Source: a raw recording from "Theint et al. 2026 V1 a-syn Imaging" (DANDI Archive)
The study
Thy1-jRGECO1a mice were injected in primary visual cortex (V1) with alpha-synuclein pre-formed fibrils, which seed aggregates like those of Lewy body dementias, or with a control solution. They were imaged awake through a cranial window over the following months.

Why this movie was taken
It is one of many recordings, not chosen for what it shows. Mouse 13, awake and head-fixed, was filmed 4 months after injection; the file does not say which injection it got. One imaging plane in upper-layer V1, depth not given. jRGECO1a is a red calcium indicator that brightens in neurons and their processes when they fire; this channel does not report aggregates. Left: fluorescence. Right: rise above baseline (dF/F against each pixel's 30th percentile, black 0%, white +78%) in the same field; faint flickering grain is photon noise. By protocol, gratings drifting in one of 8 directions were shown to the opposite eye for 1 s, with 3 s of gray between; onsets and directions are not in the file. Excerpt of 59.6 s, 150 frames, 0.4 s apart (four 10 Hz frames averaged, so fast events are blurred). Pixels 1.1 µm. Aligned in-plane only; motion in depth and bleaching are uncorrected. The picture may be rotated or mirrored.

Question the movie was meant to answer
What activity do V1 neurons show during grating presentation, in which cells and when, for comparison across injection groups and months?

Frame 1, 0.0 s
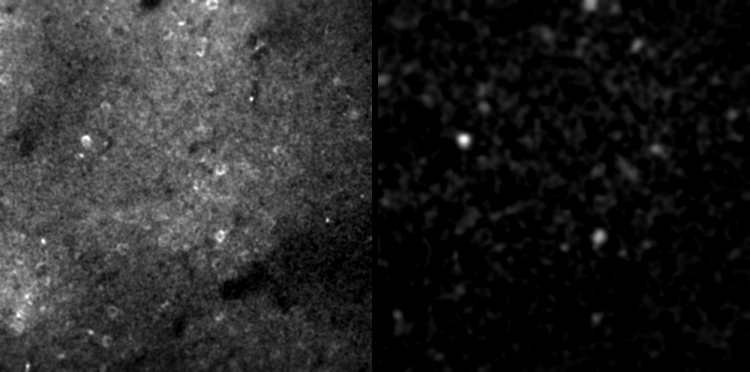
Upper-layer V1 here is a sheet of excitatory, mostly pyramidal neurons, whose jRGECO1a-filled cell bodies appear as small rings because the indicator is largely kept out of the nucleus. The haze between them is neuropil, the dendrites and axons that carry their inputs and outputs, and the dark gaps are probably blood vessels or their shadows. The small, steady-looking bright dots may be processes cut end-on or indicator accumulated in lysosomes, which is known for these Thy1 lines [PMC6181368].

When a neuron spikes, calcium enters through voltage-gated channels and binds the indicator, which brightens quickly. In V1 of Thy1-jRGECO1a mice the signal then halves in about 0.11 to 0.18 s [PMC6181368], so a cell that stays bright for several steps is probably still firing. In mouse V1, many such cells prefer particular grating directions, and running or arousal scales their responses. The experiment asks whether seeded alpha-synuclein pathology alters this activity, but this mouse's injection is not stated.

At this moment activity is sparse. One neuron stands far above its own baseline, so it has probably just fired a burst, and a second, below and to its right, is moderately raised. A few other somata are weakly elevated, while most labelled cells and the neuropil stay near baseline. Without stimulus times, the burst could be grating-evoked or spontaneous.

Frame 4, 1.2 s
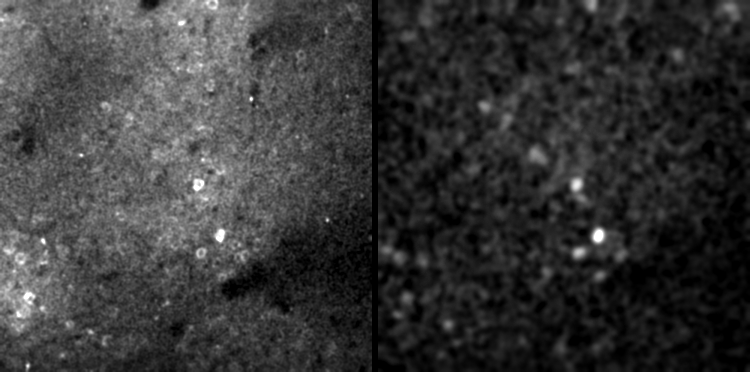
The population has moved from scattered single-cell activity to a small co-active group on top of a broad, weak rise. The neuron that led at the start fell most of the way by 0.4 s and was near baseline by 0.8 s, which fits a brief burst that ended as calcium was cleared. Its partner below and to the right also faded, then jumped at 1.2 s to the strongest signal in the field, so it has fired anew. A neuron above and to its left rose in the same 0.4 s step, with a weaker one just below and to its left.

The neuropil brightened slightly at the same moment, suggesting that many axons and dendrites became active together. A grating onset driving neurons with matching preferences could do this, as could arousal or a spontaneous network event. Slight movement in depth could add to the broad rise, but would less easily explain such strong, selective somatic jumps.

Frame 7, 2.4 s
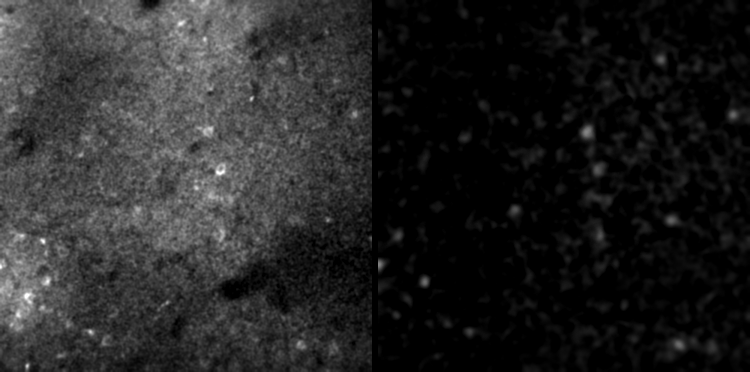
The co-active group is subsiding. The strongest neuron stays high through 1.6 s, then loses much of its signal by 2.0 s and is faint now, while its companions were already dimming at 1.6 s. Brief firing followed by calcium clearance would fit. One neuron near the lower left joined late, standing out at 1.6 s before fading, so recruitment was not fully simultaneous.

The brain is also moving in depth, as can happen when an awake mouse moves. The steady bright dots, which calcium does not control, have lost about a quarter of their contrast since 1.2 s, and other somata come into view as the group's rings go. The neuropil's drop, below baseline on the left, therefore cannot be read simply as network silence, nor the weak new somata as new firing.

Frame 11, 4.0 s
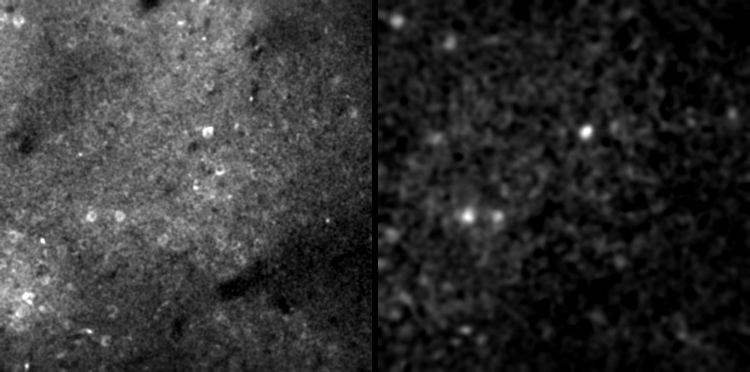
Activity passes to different neurons, and then a broader rise begins. The neuron just above the centre, faint at 2.4 s, is strong at 2.8 and 3.2 s, dips at 3.6 s and is high again now, which fits repeated bursts. Another toward the top lights up at 2.8 s and is nearly gone by 4.0 s, as after a short burst. Two neighbours at lower left appear together only now, while the neuropil, recovering since 3.2 s, is raised mainly on the left.

The tissue stays displaced in depth through this interval: the bright dots are dimmest at 2.8 s, with little more than half their 1.2 s contrast, and recover gradually since. This one-way recovery does not explain why a soma at the left edge and one at lower right are clear at 2.8 and 3.6 s but weak at 3.2 s, so their flicker probably includes real firing, although its size is uncertain. The lower-left pair is the clearest firing, jumping to 50 to 70% above baseline in one step while the dots change little. Coming 2.8 s after the first group, it cannot also be a prompt onset response if that group was, given the 4 s cycle.

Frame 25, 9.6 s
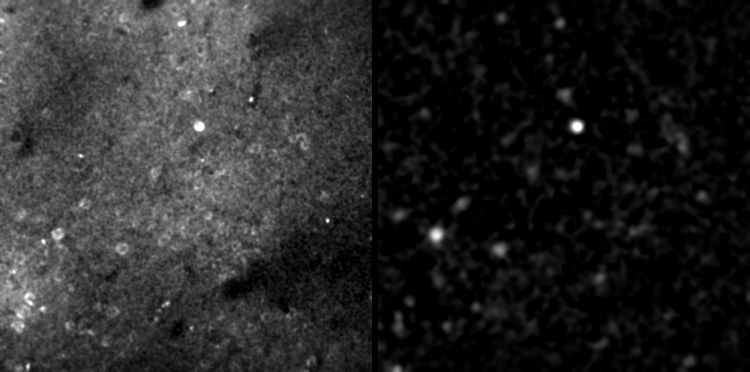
Firing keeps passing from one small set of neurons to another, with one cell active for much longer. The lower-left neuron, already visible at 4.0 s, saturates at 4.8 s, stays there through 7.2 s and is weak by 8.4 s. This outlasts any single jRGECO1a transient, so it probably fired repeatedly for more than two seconds. The central neuron and the pair had largely faded by 4.8 s, but the broadest recruitment so far followed at 5.2 s, with about a dozen somata raised over the brightest neuropil yet.

By 8.8 s a cell just above the centre is intensely bright, and it stays so now, joined from 9.2 s by a different lower-left neuron. It touches the earlier central neuron but is a separate cell, and its filled disc may reflect display saturation or a cut missing the nucleus.

Neuropil is raised around 4.8 to 5.2 s and again at 7.6 to 8.8 s, then slips just below its average now. This roughly suits the 4 s grating cycle, but two episodes are too few to show locking. The bright dots regained their contrast by 4.8 s and have kept it, so the plane is now steady and these changes read as calcium.

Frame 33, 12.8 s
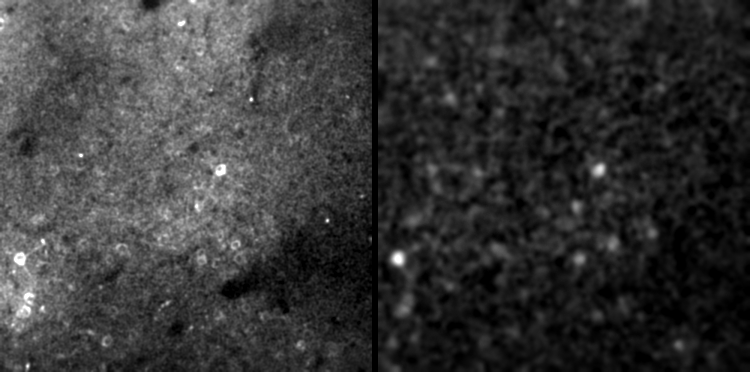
The network falls quiet for about two seconds, then two neurons fire together on a broad rise. By 10.0 s the intensely bright cell just above the centre and the lower-left soma have both lost most of their signal, while neuropil drops below baseline almost everywhere. A fall within one step is not too fast for spiking to have stopped, because jRGECO1a halves in under 0.2 s in these mice [PMC6181368]. The bright dots keep their contrast, so the drop is a real fall in calcium across the neuropil, not a lost plane or lost light. The upper cell lingers weakly until 10.8 s. Two somata near the top stand out briefly at 11.2 s, and almost none do at 11.6 s as the neuropil recovers.

Several somata near the vessel are modestly raised by 12.4 s. At 12.8 s a neuron right of centre and another at the left edge jump strongly, while neighbouring rings keep their shape, so they have fired. Broad rises near 4.8, 8.8 and now 12.8 s fit the 4 s grating cycle better than before, but the gradual recovery blurs the onset, and arousal remains possible.

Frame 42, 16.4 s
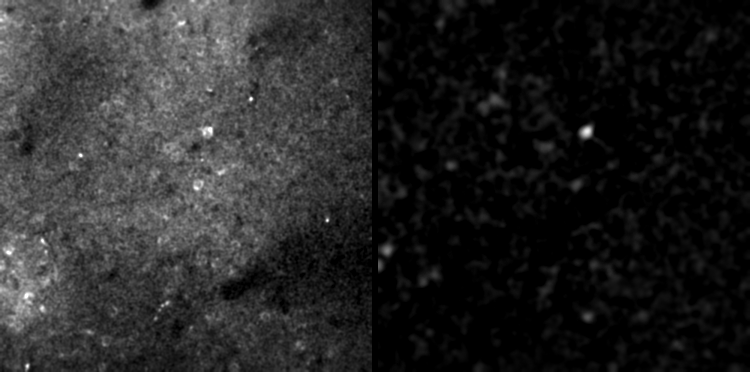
The circuit passes from one small active group to another, with a near-silent gap between. The neurons right of centre and at the left edge climb a little further by 13.6 s, probably through continued spiking, as two cells below the latter join. Both have lost much of their signal by 14.0 s, when a cell just below the central one rises, and almost every soma is near baseline by 14.4 s.

At 15.2 s the neuropil brightens with two strong cells at the left of the field and only modest somata elsewhere. By 15.6 s the neuropil peaks as a central neuron and one at the left edge saturate, so local firing follows the first neuropil rise by at most one step, and shared input and firing can hardly be separated. A second central neuron, just above the first, peaks at 16.0 s. Now only this upper cell stays strong; its partner's ring remains but its rise is nearly gone, which fits an earlier and shorter burst.

Neuropil has fallen slightly below baseline while the bright dots keep their contrast, so the drop is probably less calcium in the neuropil. The rise of 15.2 to 15.6 s came only 2.4 s after that at 12.8 s, which a 4 s cycle allows if each cycle evokes two responses, for example to a grating's onset and offset.

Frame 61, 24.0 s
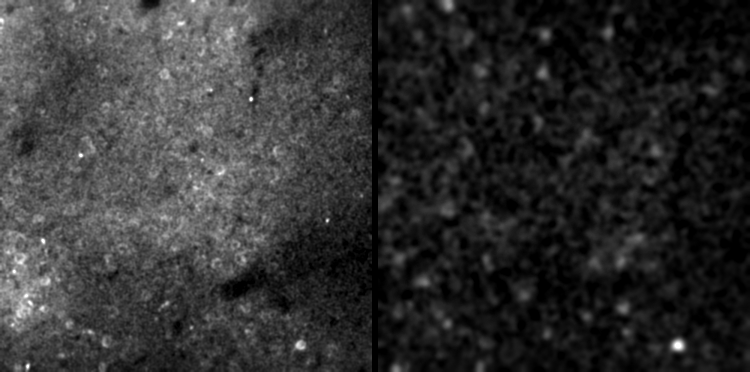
The circuit keeps handing activity between different small groups, interrupted by two field-wide lows. The upper central cell has lost its signal by 16.8 s, as expected once spiking stops. At 17.2 s a different group leads, with several cells below the vessel and one left of centre raised over a brief neuropil rise. The field then sinks to its deepest low so far at 18.4 s, when no soma stands out. At 18.8 s one cell left of centre returns first, and by 19.2 s the broad signal is back.

The clearest joint event spans 21.2 to 21.6 s: a strong neuron at upper left and its neighbour lead, and one near the centre and others at lower left and near the vessel join. The central one touches the 16.4 s cell but is different, so neighbours are recruited separately. The neuropil hardly rises with them, so this is selective firing. Nearly all fade by 22.8 s, and the field bottoms at 23.2 s. Now a lower-right neuron dominates, having jumped within one step on a steady plane.

The bright dots keep their contrast through both lows, so these are drops in neuropil calcium. They are 4.8 s apart, and rises come at 17.2, 19.2 to 20.4 and 24.0 s, so this stretch alone shows no clean 4 s rhythm.

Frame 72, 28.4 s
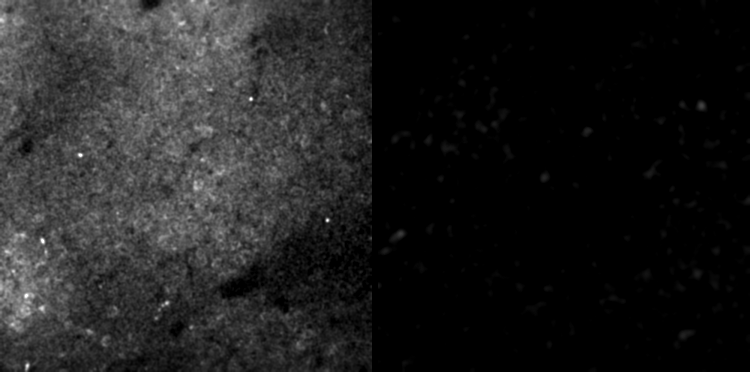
A broad rise recruits several separated neurons, then a small central group takes over before the whole field dims. At 24.8 s the neuropil brightens as two lower-left neurons and one left of centre stand out, while the lower-right cell has lost much of its peak. By 25.6 s the lower of the pair is saturated, and a strong upper-left neuron, with weaker ones at the top and right, has joined. The upper of the pair drops within one step at 26.0 s, whereas the lower declines slowly through 26.8 s, probably because it kept firing. The bright dots dim by up to a quarter from 25.2 to 26.0 s, so a brief depth shift makes these sizes uncertain.

At 27.2 s one central neuron is intense together with one at the left edge, and at 27.6 s a second central neuron, just above the first, takes over. The same cells fired in the same order at 15.6 and 16.0 s, which suggests a repeated drive. The upper cell has lost most of its signal by 28.0 s, as this fast indicator allows once spiking stops. By 28.4 s almost everything is below baseline, but the bright dots are undimmed, so the neuropil's calcium has fallen and the plane has not moved.

This low comes 5.2 s after the one at 23.2 s, so the lows do not follow a strict 4 s rhythm.

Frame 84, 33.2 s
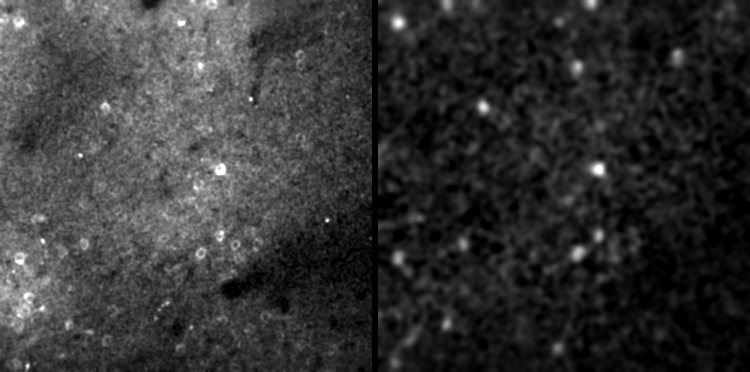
A brief recruitment of a few cells gives way to a lull of one to two seconds, then many somata fire together. At 29.2 s two neurons left of centre stand out over a modest neuropil rise and stay high at 29.6 s. By 30.0 s the lower one is fading and the upper is nearly gone, while the neuropil drops in the same step, and almost every soma is near or below baseline by 30.8 s. The bright dots keep their contrast, so spiking has stopped and calcium has been cleared.

An upper-left neuron is raised from 31.6 to 32.4 s, joined by one at lower left, before the wider surge at 33.2 s. There a central neuron saturates and about ten others rise. The plane has not moved: the bright dots are unchanged and the dark gaps keep their relative depth, so the recruitment is real. Several of these cells, including two beside the vessel and one at upper left, also rose together at 1.2 s, and the whole pattern resembles that moment. The gap of 32 s equals eight 4 s cycles, as expected if the eight directions return in a fixed order, so this ensemble probably answers one direction. The 4 s step from 29.2 s also suits the grating cycle.

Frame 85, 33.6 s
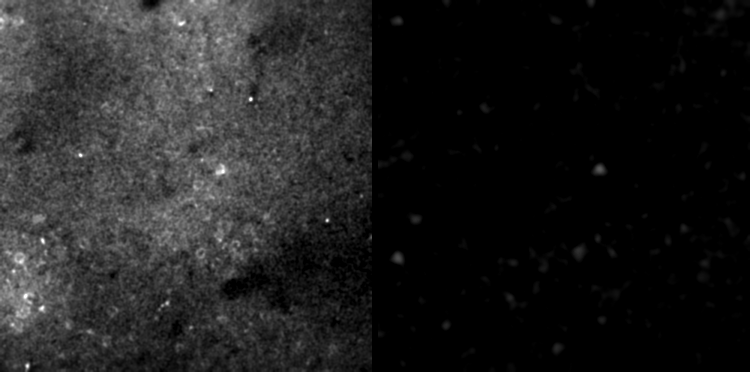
The surge is over within a single 0.4 s step because the recruited neurons stop firing together. In Thy1-jRGECO1a mice the signal halves in about 0.11 to 0.18 s [PMC6181368], so one step should leave at most about a fifth of it, and the neurons at upper left, top and upper right keep between almost nothing and a quarter. Their rings fade with the signal because resting jRGECO1a is dim in many of these cells. The bright dots and the vessel shadows are unchanged, which argues against a shift in depth.

The central neuron still stands out most, at about a third of its peak, with weaker residual signals at lower left and near the vessel, so these cells probably fired slightly longer or more strongly.

The neuropil falls below baseline almost everywhere in the same step. Neuropil in mouse V1 responds strongly to moving gratings and also varies coherently over wide areas without them [PMC5519560], so a shared input has probably been withdrawn, although the movie cannot say whether that input was visual or related to arousal.

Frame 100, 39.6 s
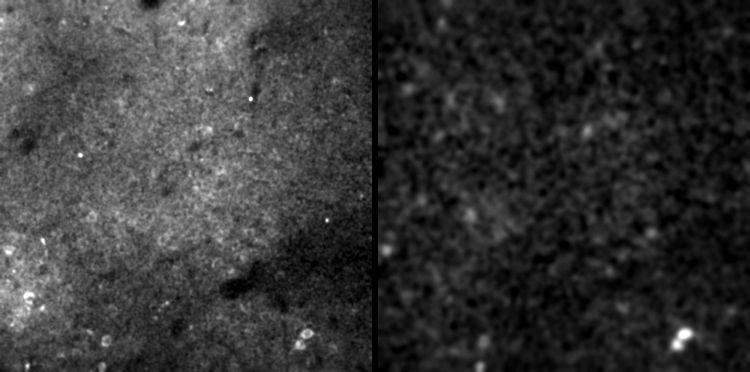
The circuit moves from a field-wide low into diffuse activity, then single-cell firing, and finally strong firing in two adjacent neurons. At 34.4 s the central neuron's ring remains but its rise is gone, so its transient has ended.

At 35.2 s one upper-left neuron fires, and by 35.6 s the neuropil is broadly raised with only modest somatic signals, as if many axons and dendrites share input without strong local firing. The rise wanes by 37.6 s, when one neuron near the top stands out and a lower-left one begins to. That lower-left neuron holds through 38.8 s, joined by the same upper-left cell, while the neuropil on the left is below baseline around 38.0 to 38.4 s.

Now the neuropil rises again and two touching lower-right cells saturate. The upper one climbs over three steps and the lower jumps in one, while the bright dots keep their contrast, so both have fired. The broad rises at 35.6 and 39.6 s are one grating cycle apart. The 35.6 s rise followed the 33.2 s surge by 2.4 s, the same spacing as 12.8 to 15.2 s, which suggests that a cycle can hold two rises.

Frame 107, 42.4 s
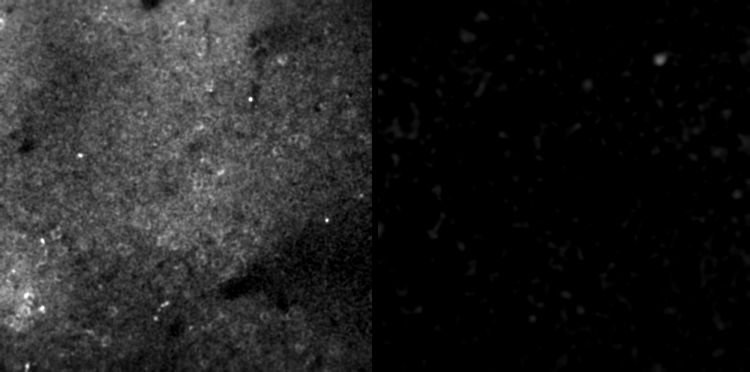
Firing passes from the lower-right pair to two touching central neurons in turn, then to a wider group. The lower cell of the pair fades fastest; its neighbour is still raised at 40.4 s and weak by 40.8 s, when another neuron just below begins a separate rise that peaks at 41.2 s. The right-hand central cell builds to a peak at 40.4 s. Both central cells are raised together at 40.8 s as the neuropil brightens, but the left one alone saturates at 41.2 and 41.6 s. The plane is steady, so the two probably receive partly different input.

A lower-left neuron peaks with the left central cell at 41.2 s, and neurons at upper left and farther down on the left join strongly at 41.6 s. The left central and first lower-left cells also fired together at 9.2 to 9.6 s, 32 s earlier, again eight grating cycles. Most are fading by 42.0 s, when an upper-right cell peaks, and by 42.4 s it alone stands out. Almost the whole field is then below baseline while the bright dots keep their contrast, so neuropil calcium has fallen with the firing.

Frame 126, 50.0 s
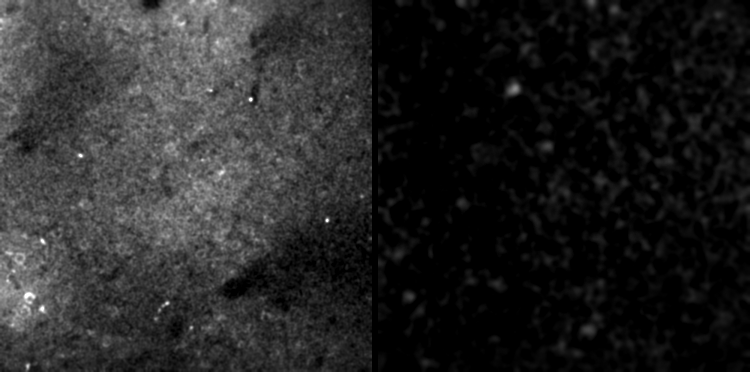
The circuit swings between field-wide lows and broad rises, with different neurons firing in each. The neuropil has partly recovered by 43.6 s, when a left-edge neuron stands out, and the right-hand cell of the touching central pair is modestly raised at 44.0 to 44.4 s. From 44.8 to 45.6 s a different neuron right of centre saturates together with one near the left edge. These are the two that fired together from 12.8 to 13.6 s, 32 s or eight grating cycles earlier, so one direction probably drives both. They fire while the neuropil is already falling, so strong local firing does not require a broad rise. By 46.4 s almost everything is below baseline while the bright dots keep their contrast, so the low is a real drop in calcium.

At 47.2 s a left-edge neuron is strong as the neuropil recovers, and at 47.6 s activity is diffuse. By 48.8 s a small group below the vessel leads, the same place where a group fired at 17.2 s, and at 49.2 s a neuron beside the vessel and one at left take over. Those signals have now largely gone, and one neuron up and left of centre stands out while the left-hand neuropil sinks.

Lows at 42.4, 46.4 and, partially, 50.0 s suit a 4 s cycle. Bright dots that never follow them argue against stimulus-linked movement.

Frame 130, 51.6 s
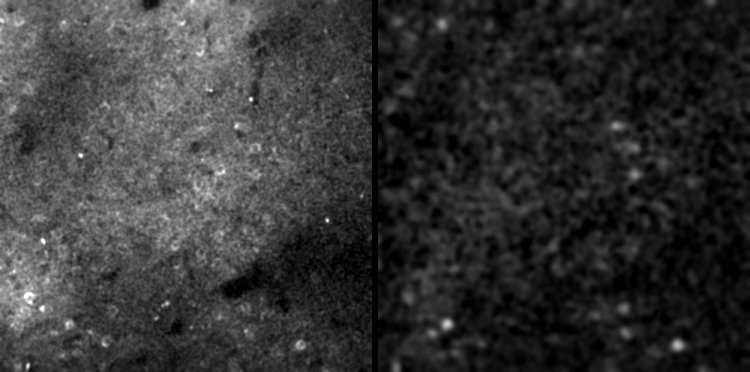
The network recovers from a field-wide low into a diffuse rise that recruits a new, scattered set of neurons. At 50.4 s nearly all tissue is below baseline and the cell up and left of centre has lost its signal, leaving one upper-left soma as the clearest exception. The bright dots keep their contrast, so this is low calcium on a steady plane.

Neuropil recovers in steps, including at lower left by 50.8 s, and is raised across most of the field now. A lower-left neuron builds over the same three steps, which fits continued spiking, and cells right of centre join from 51.2 s. The lower-right neuron jumps within one step, and it is one of the touching pair that fired at 39.6 s. The upper-left soma vanishes at 50.8 s before returning, as with two short bursts.

The last low bottomed at 50.4 s, not 50.0 s, putting three successive lows 4.0 s apart. That strengthens the case for cycle-linked pacing, more likely through visual drive than through movement.

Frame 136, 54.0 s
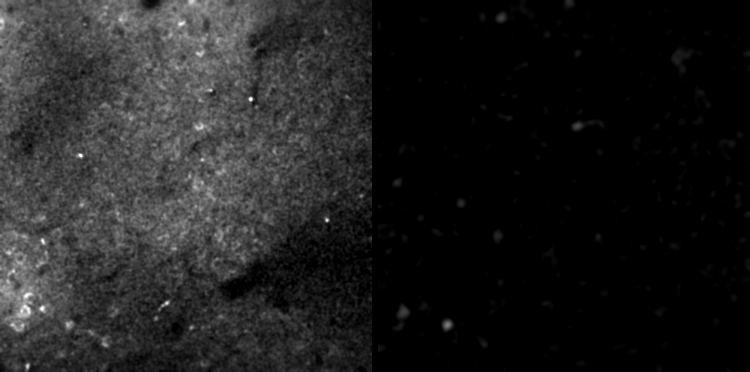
One active set gives way to another, and both end in a fall of the neuropil. At 52.0 s the neuron right of centre and the lower-right cell brighten further, and by 52.4 s the first has lost most of its signal and the second about half. A central neuron, barely raised at 52.8 s, is intense at 53.2 and 53.6 s, with others at upper right and lower left. Neuropil rises clearly only at 53.6 s, so here local firing came before the broad activity.

The lower-left neuron that had been building drops at 52.0 s and is strong again from 52.8 to 53.6 s, as in two bouts of firing. It, the central neuron and an upper-left one also fired together at 21.2 to 21.6 s, 32 s earlier, so another ensemble has returned after eight grating cycles.

Now nearly everything is below baseline, with weak remnants in the central and lower-left cells. The bright dots keep their contrast, so spiking has stopped and calcium has fallen. This low follows the last by 3.6 s, roughly continuing the 4 s pacing.

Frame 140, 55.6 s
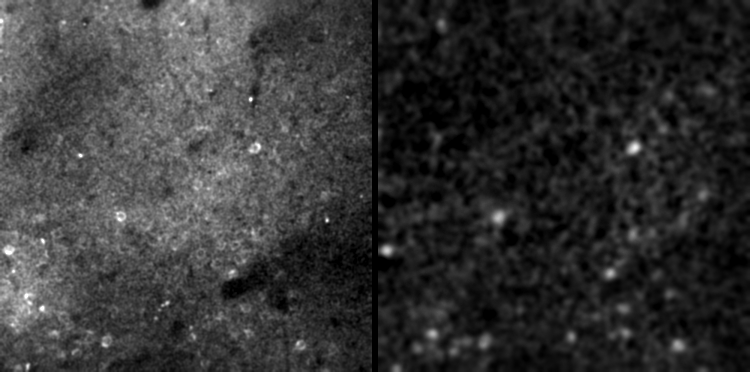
The network recovers from the field-wide low in two stages: the neuropil returns partway within 0.4 s, then a stronger, widely shared rise arrives at 55.6 s. In between, only a few cells stand out in turn. One just right of centre is raised at 54.4 s and weaker by 54.8 s, when a left-edge neuron stands out.

A neuron left of centre builds from a faint ring at 54.8 s through 55.2 s to a strong signal now, which fits repeated spiking. The left-edge cell dips and then returns, as do weaker rings along the lower field. Another cell right of centre appears within one step on a steady plane, so it has just fired.

Broad activity at 47.6, 51.6 and now 55.6 s matches the 4 s grating cycle and supports cycle-linked drive. The extra rise at 53.6 s comes 2.0 s before this one, and similar pairs at 12.8 and 15.2 s and at 33.2 and 35.6 s suggest two response times in each cycle.

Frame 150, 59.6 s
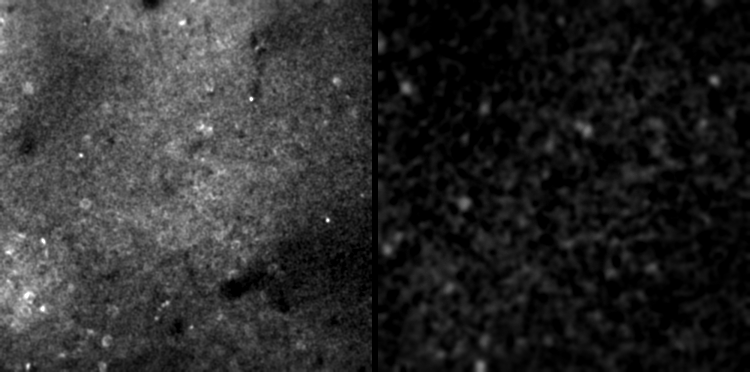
The coordinated rise collapses, one more strong surge follows, and the excerpt ends in weaker, scattered activity. At 56.0 s the lower-right neuron is still raised, 32 s after it dominated at 24.0 s. By 56.4 s the neurons left and right of centre have lost their signal, as expected after spiking stops, while the left-edge cell fades more slowly. Few cells exceed baseline at 56.8 s, and the neuropil is low at 57.2 s.

At 57.6 s one neuron near the top and another at lower left are strongly raised while the left-hand neuropil is still low. Both were strong at 25.6 s, 32 s earlier. At 58.0 s the lower-left cell saturates and cells toward the top and the centre join on a neuropil rise of about 8% above its mean, which fades by 58.8 s. An upper-left soma is raised from then until now, joined by weak cells near the centre and at upper right.

The bright dots keep their contrast throughout, so these are calcium changes. Over the whole minute, about two fifths of the active cells follow a 4.0 s period, and whole ensembles recur best after 32 s. That matches eight directions shown every 4 s in a fixed order, so much of this firing is probably direction-specific visual response. Pathology cannot be assigned without injection identity.

